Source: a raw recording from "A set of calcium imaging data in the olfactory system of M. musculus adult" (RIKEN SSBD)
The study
In vivo two-photon GCaMP imaging of the adult mouse olfactory system, from sensory neurons to mitral/tufted cells, comparing activity during nasal airflow and during odors at several dilutions.

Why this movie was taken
It is one trial of a concentration series with acetophenone, guaiacol and blank (no odor) trials. The mouse is living and tracheotomized, with artificial sniffing, one cycle per 0.6 s (inferred). The target is mitral/tufted cells expressing GCaMP3 (dendrites in glomeruli, inferred). Odor: guaiacol 1:900, inferred from the file label. Stimulus times are not recorded; onset at about 55 s is inferred from sampled trials of this series. Both panels show the same 505 x 24 µm strip, 0.66 µm per pixel. Top: fluorescence in gray, fixed contrast, lightly smoothed. Bottom: dF/F against the mean of 48-53 s, 4 µm blur: black no change, red +30%, yellow +80%, white +150% or more, blue -25%, cyan -50%. Detector offset is not subtracted. The 198 frames, 0.111 s apart, each average 3 scans and cover 48.0-69.8 s of a 73 s recording. No motion or bleaching correction, so movement, focus drift or bleaching can also change the colors. No structures are labeled.

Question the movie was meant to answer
Does fluorescence along this strip change around the time of guaiacol at this dilution, and if so where, when and in which direction?

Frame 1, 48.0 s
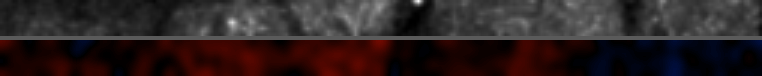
Mitral and tufted cells, the output neurons of the olfactory bulb, send apical dendrites into glomeruli, where each tuft takes input from sensory axons that, as known from other work, carry a single odorant receptor type. GCaMP3 in these cells brightens as calcium enters during depolarization and spiking, so the signal reports output-neuron activity with a lag of a few hundred milliseconds. Local interneurons can suppress the same cells, so odor may raise or lower calcium. Artificial sniffing draws air through the nose about every 0.6 s, and airflow itself can drive some sensory neurons mechanically. The trial asks what guaiacol at 1:900 adds to that rhythm.

The cells are now at rest with respect to odor, if onset is near 55 s. Finely textured neuropil forms several domains separated by dark gaps, probably neighbouring glomeruli with their dendritic tufts, though nothing is labelled. The tissue is not uniform: calcium signal sits modestly above the 48–53 s mean in the domains left of the main dark gap and more weakly just beyond it, and slightly below at the far right end. This could be airflow-locked or spontaneous activity, but one frame cannot separate these from slight movement, focus drift or bleaching.

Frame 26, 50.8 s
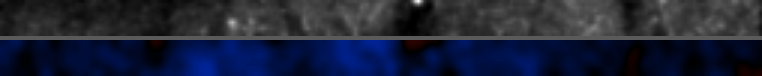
The output neurons are still in their pre-odor state, and their calcium rises and falls once per artificial sniff, about every 0.6 s, without a lasting trend. Each sniff moves the signal about 8% above and below its mean in the two domains left of the main dark gap, about 3% in the far left and in the tissue between the gaps, and only about 2% in the far right. At 50.8 s all five are in a trough, so the raised state at 48.0 s was one such pulse.

The domains keep nearly the same phase, with the one just left of the gap, with its converging, probably dendritic, processes, leading the far left by a little under 0.1 s. In other work nasal airflow alone entrains bulb output, and stopping it removes the slow rhythm (PMC3027679), so airflow-sensitive sensory axons probably drive these pulses, more strongly in some glomeruli than in others. Each domain brightens and dims as a whole and the neuropil texture holds its place, which argues against sideways movement; a small rhythmic depth shift could still add to it. Any guaiacol response must exceed or outlast these pulses.

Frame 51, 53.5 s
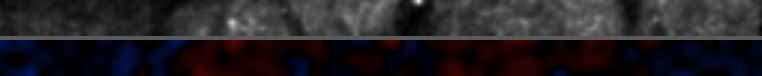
The output neurons remain in the pre-odor state, and each sniff still produces one brief calcium pulse. From 50.8 to 53.5 s the pulses keep the same 0.6 s spacing and the same ranking: largest in the two domains left of the main dark gap, small in the far left and between the gaps, barely visible in the far right. The strongest single pulse, about +11% at 51.6 s, runs along the converging, probably dendritic, processes beside the gap. At 53.5 s the pulse is fading, with the farther left domain and the tissue between the gaps faintly raised and the far left slightly low.

The steady ranking suggests that the glomeruli differ in how strongly airflow drives them, probably because their receptor neurons differ in mechanical sensitivity or resting drive. Averaged over a sniff, no domain moves away from its baseline by more than a few percent, as expected before the inferred odor onset.

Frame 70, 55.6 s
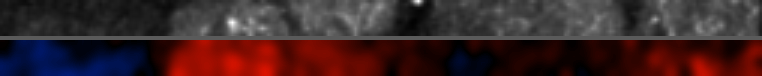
The output neurons now appear to begin responding to guaiacol, and the response differs between domains. Through 55.0 s their calcium followed the sniff rhythm unchanged. The next pulse, at 55.2 s, reached only about +8 to +13% in the two domains left of the main dark gap, hardly more than an ordinary sniff, but patches of the far right domain brightened beyond their earlier range. On the sniff after that, by 55.6 s, the domain farther from the gap has climbed to about +20%, beyond any earlier swing, its neighbour to about +13% and the far right to about +10%, while the tissue between the gaps stays near baseline.

Guaiacol-sensitive sensory axons probably release glutamate onto the tufts of particular glomeruli, depolarizing them within a sniff or so. The dim far left instead has stayed about 6% below baseline since 55.0 s and skipped its usual pulse at 55.2 s, so it seems to have lost its sniff-driven input, through local inhibition or weaker receptor drive. Opposite changes bounded by domain edges, with the texture in place, argue against a uniform focus shift. Persistence over coming sniffs must confirm the response.

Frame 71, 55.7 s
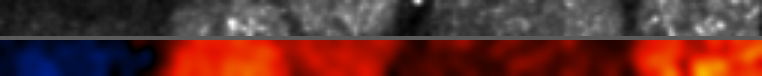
The output neurons beyond the second dark gap, in the far right domain, have now joined the response and overtaken the others. Within about 0.1 s their calcium signal jumped from patchy and weak to above +30% almost throughout, reaching roughly +60% in places, as bright spots in the neuropil, probably tuft dendrites, lit up. A rise this steep fits GCaMP3 reporting a synchronized burst of depolarization and spiking, probably driven by one sniff's glutamate release from guaiacol-sensitive axons.

The domain farther left of the main gap leads the far right by no more than about 0.1 s but climbs less steeply, now near +35%, and its neighbour beside the gap follows at about +25%. Differences in receptor sensitivity or local inhibition could set these unequal slopes. The tissue between the gaps is only faintly raised and the far left is still slightly below baseline, so the strong rise remains domain-specific, which a shared focus shift would not easily produce. Whether it outlasts this sniff is not yet known.

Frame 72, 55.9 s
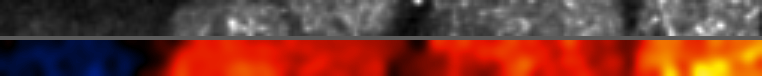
The output neurons between the two dark gaps have now joined the response. Their calcium signal rose from about +10% to about +30% across nearly the whole domain within one frame, so the earlier impression that this tissue was spared was only a delay. The far right domain is still climbing, to about +80% in its brightest spots and about +55% overall, while the two domains left of the main gap have passed the top of their pulse at about +35% and +25%.

Guaiacol therefore seems to recruit these presumed glomeruli in sequence within one sniff, over about 0.1–0.3 s. In other work mitral and tufted cells differ widely in how soon they respond to the same inhaled odor, more than their sensory input alone explains (PMC6597857), so weaker sensory drive or stronger early inhibition could explain the late domain. A focus shift is less likely, because the left domains did not rise with it and the texture stays in place. The far left remains about 5–6% below baseline and still shows no sniff pulse, which suggests a weak suppression there.

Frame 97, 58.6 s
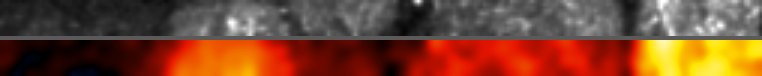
Guaiacol is now sustaining activity in most of these output neurons over five sniffs, each adding a calcium pulse to a raised level. In the far right domain the pulses grow from about +55% at 55.8 s to +74, +97, +109 and nearly +120% by 58.3 s, and the troughs between them rise from about +30% to +80%, most strongly along a thin, probably dendritic, process. Calcium probably adds up because the next sniff arrives before it clears; growing glutamate release is another possibility, since some glomeruli facilitate over repeated inhalations (PMC8059884).

The farther left domain pulses to about +50–57%. The one beside the gap peaks near +35% at 57.0 s, then weakens to about +27% and falls almost to baseline between sniffs, so its drive is weakly sustained. The domain between the gaps peaks near +55% at 56.6 s and eases. Odor also spreads the timing: the left domains peak first, the far right about 0.1 s later and the tissue between the gaps about 0.2 s later, whereas before odor all peaked within about 0.1 s. Receptor affinity or inhibition could set this order. The far left, nearly without sniff pulses until about 57.5 s, has crept from about -5% to just above baseline.

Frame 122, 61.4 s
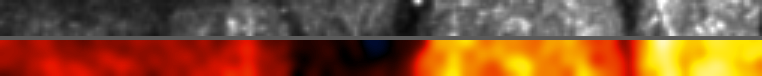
Guaiacol keeps the far right output neurons strongly active: every sniff lifts their calcium to about +120%, with the thin, probably dendritic, process near +145%, and it falls only to about +80% between sniffs. This plateau holds until about 60.7 s, and the last pulse, at 61.3 s, is lower, near +95%. Repeated receptor input probably refills calcium before the signal recovers. The left domains keep their sniff timing but weaken, the farther one from pulses of about +55% to +45%, its neighbour from about +24% to +14% with troughs at baseline. Receptor adaptation or local inhibition could explain this.

The domain between the gaps sags to pulses of about +36%, then instead of an ordinary pulse surges to +60% by 61.4 s, its highest level yet. A stronger sniff-driven burst or release from inhibition could produce this.

The far left rises steadily, from about +3% averaged over a sniff to about +16%, and stands at +22% at 61.4 s, which fits delayed recruitment. Its neighbour's texture stays unchanged meanwhile, so a depth shift is an unlikely cause of this slow rise.

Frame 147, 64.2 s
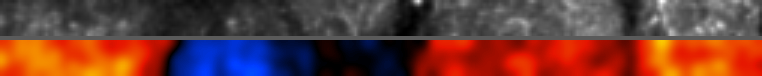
Guaiacol delivery has probably just ended, because all five domains change course together within about half a second of 61.4 s. The farther left domain misses its next sniff pulse, falls from about +24% through baseline by 61.7 s and settles near -20%, and its neighbour drops to about -10% but still pulses weakly. Far right calcium falls from about +85% to +50%, rises once more to +67% at 61.9 s, then averages about +47%. The domain between the gaps declines from +60% to about +28%. The far left does the reverse, jumping from +22% to +45% by 62.0 s and then holding near +50%.

An inverted state after odor is known from mouse mitral and tufted dendrites, where excited glomeruli fall silent and others become active (PMC13066794). Periglomerular or granule cells may inhibit the suppressed cells, but their sensory axons may instead release less glutamate than at rest: in other work suppression of these cells nearly always came with a fall in glutamate (PMC8059884). The suppressed domain's texture fades as its bright processes dim, so a small depth shift could contribute; the same pair of changes after a stronger guaiacol trial of this field, and its absence in the blank, makes that unlikely as the main cause.

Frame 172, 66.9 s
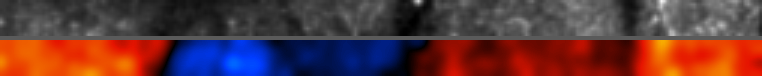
The output neurons have settled into a split state: over these 2.7 s the far left holds near +44%, easing slightly, while its neighbour stays near -18%. Brief leftover calcium would probably have cleared by now, so the far left plateau implies continuing drive and the dip next door implies that its resting drive has been lost or inhibited. Both still carry sniff pulses, but in the suppressed domain they are only about 3% either way, less than half their pre-odor size, as expected if the airflow-driven input there is weakened along with the resting level.

The domain beside the main gap pulses once per sniff at nearly its pre-odor size, while its average climbs from about -9% to -3%; its excitatory guaiacol response has ended and its post-odor dip is lifting. Far right calcium pulses between about +28 and +49%, and its peaks now come about 0.2 s later in the sniff than earlier in the response, so a different balance of input, perhaps less direct receptor drive, probably sustains it. The domain between the gaps drifts from about +28% to +17% as its drive weakens.

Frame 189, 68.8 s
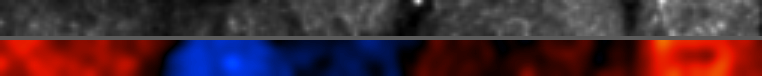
The output neurons' post-odor excitation is fading, and suppression next to it is slowly lifting, with a pulse on every sniff. Averaged over a sniff, far left activity declines from about +38% to +26%, and the domain between the gaps from about +16% to +9%. The far right neurons pulse to about +49% at 67.3 s and +39% at 68.2 s, then stay near +29%, less in their centre, with the probable dendrite the brightest part, near +35%. Weakening of the drive left behind by the odor probably explains this.

The two domains left of the main gap rise near 67.2, 67.9 and 68.4 s and fall between, the one beside the gap slightly ahead, at the 0.6 s sniff spacing. The domain beside the gap swings about 8% either side of baseline, its full pre-odor size, so its airflow-driven input looks restored. The suppressed domain still pulses only about half as strongly, between about -21% and -8%, each peak a little higher than the last: its neurons probably still receive sniff-timed drive on a lowered level. At 68.8 s most domains are in or near a trough, so they look dimmer than their average.

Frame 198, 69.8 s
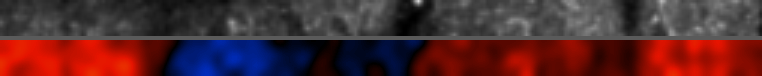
The output neurons end the observed period still split, with sniff-timed pulses riding on lasting excitation or suppression. The two domains left of the main gap rise at about 69.0 and 69.6 s and sink between, keeping the 0.6 s rhythm. Sniff-locked input lifts the suppressed tufts from about -20% to about -10% without bringing them to baseline, while their neighbour swings about 8% around baseline. Each domain brightens as a whole and stays in place, so sideways movement is an unlikely source, although a small rhythmic depth change could add to it.

The far left pulses to about +32% near 69.1 s, dips to +20% and partly recovers. The domain between the gaps pulses between about +5 and +14%, and the far right eases to about +23–28% with little rhythm left.

Around the inferred guaiacol onset, calcium therefore rose early in four domains. One later became suppressed and another returned to its sniff rhythm around baseline, while the far left rose slowly and then most strongly once the others fell. Incomplete recovery could reflect slow odor clearance or activity that persists after odor, as in other work (PMC13066794). The blank trial of this field keeps only the sniff rhythm, with slow shifts below about 10%, which supports the odor's role.

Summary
Mitral and tufted cells gather receptor-specific sensory input in glomeruli, where local interneurons can suppress them; GCaMP3 reports the resulting calcium with a lag. From 48.0 to about 55.2 s, calcium in these presumed glomerular domains only pulsed with the 0.6 s sniff, by about 2 to 8% either way depending on the domain. Around the inferred guaiacol onset, output neurons in four domains brightened within about 0.3 s: the two left of the main dark gap and the far right from 55.6 s, the tissue between the gaps by 55.9 s. Each sniff then added a pulse, with the left domains peaking first and the tissue between the gaps about 0.2 s later. The far right built up to pulses of about +120% by 58.3 s and held there until about 60.7 s. The far left first lost its sniff pulses at about -5%, crossed baseline near 57.7 s and crept up. Near 61.4 s all domains changed course together, probably because the odor ended: the farther left domain reversed to about -20%, its neighbour dipped to about -10% and recovered, the far right and the tissue between the gaps decayed to about +25% and +10%, and the far left jumped to about +50% before fading to about +28%. Sniff-timed receptor drive, adaptation, and changes in glutamate release or inhibition after odor probably shaped these differences.

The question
Yes. Calcium changes clearly around the inferred onset, in both directions and by domain. Compare 48.0 s with 55.6 s (first rises) and 58.6 s (strong far right and farther left excitation, little change in the far left). The 64.2 s frame shows the farther left domain suppressed and the far left excited after the probable odor end, and 69.8 s shows this split persisting, though weaker. The blank trial of the same field shows the sniff rhythm but only slow shifts below about 10%, small dips of two domains between about 55.5 and 61.5 s among them, so airflow or valve switching cannot explain the large changes. Guaiacol at 1:100 gives the same pattern more strongly, with the far left recruited during odor and the farther left domain again suppressed afterwards; acetophenone gives a different one, exciting the domain beside the gap and suppressing the farther left domain during odor. Guaiacol is therefore the likely cause. Stimulus times are still inferred, there is no repeat at this dilution, and the texture of the suppressed domain changes somewhat, so a small depth contribution there remains possible.

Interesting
1. The farther left output neurons switched from excitation to lasting suppression near 61.5 s, just as the far left rose. Mouse mitral and tufted dendrites are known to invert their activity after odor (PMC13066794). The cause is open: lateral inhibition between glomeruli is one candidate, but strong lateral inhibition was scarce in one survey (PMC6367436), and suppression of these cells usually accompanies reduced glutamate release (PMC8059884). Confidence is moderate to high for the switch and low for its mechanism. Test with a glutamate sensor on the same tufts, silencing of local interneurons, and a calcium-independent marker.

2. Every domain followed the 0.6 s sniff before odor, but odor changed this rhythm by domain: it grew about tenfold in the far right, nearly vanished in the far left for about 2 s, and stayed at half size in the farther left domain after odor. Airflow-driven input may be strengthened or lost along with odor drive. Confidence is high for the rhythm and moderate for its neural origin, because a movement artefact should not change so differently between neighbours. Test by recording airflow, and changing or stopping the sniff rate.

3. The far right built up over about five sniffs, brightest along a probable dendrite, and its pulses came about 0.2 s later in the sniff after odor than during it. Calcium may sum across sniffs, or recruitment may grow; the later timing suggests a different source of drive. Confidence is moderate for both observations and low for the mechanism. Test with electrical recording, faster indicators and simultaneous sensory-axon imaging across dilutions.

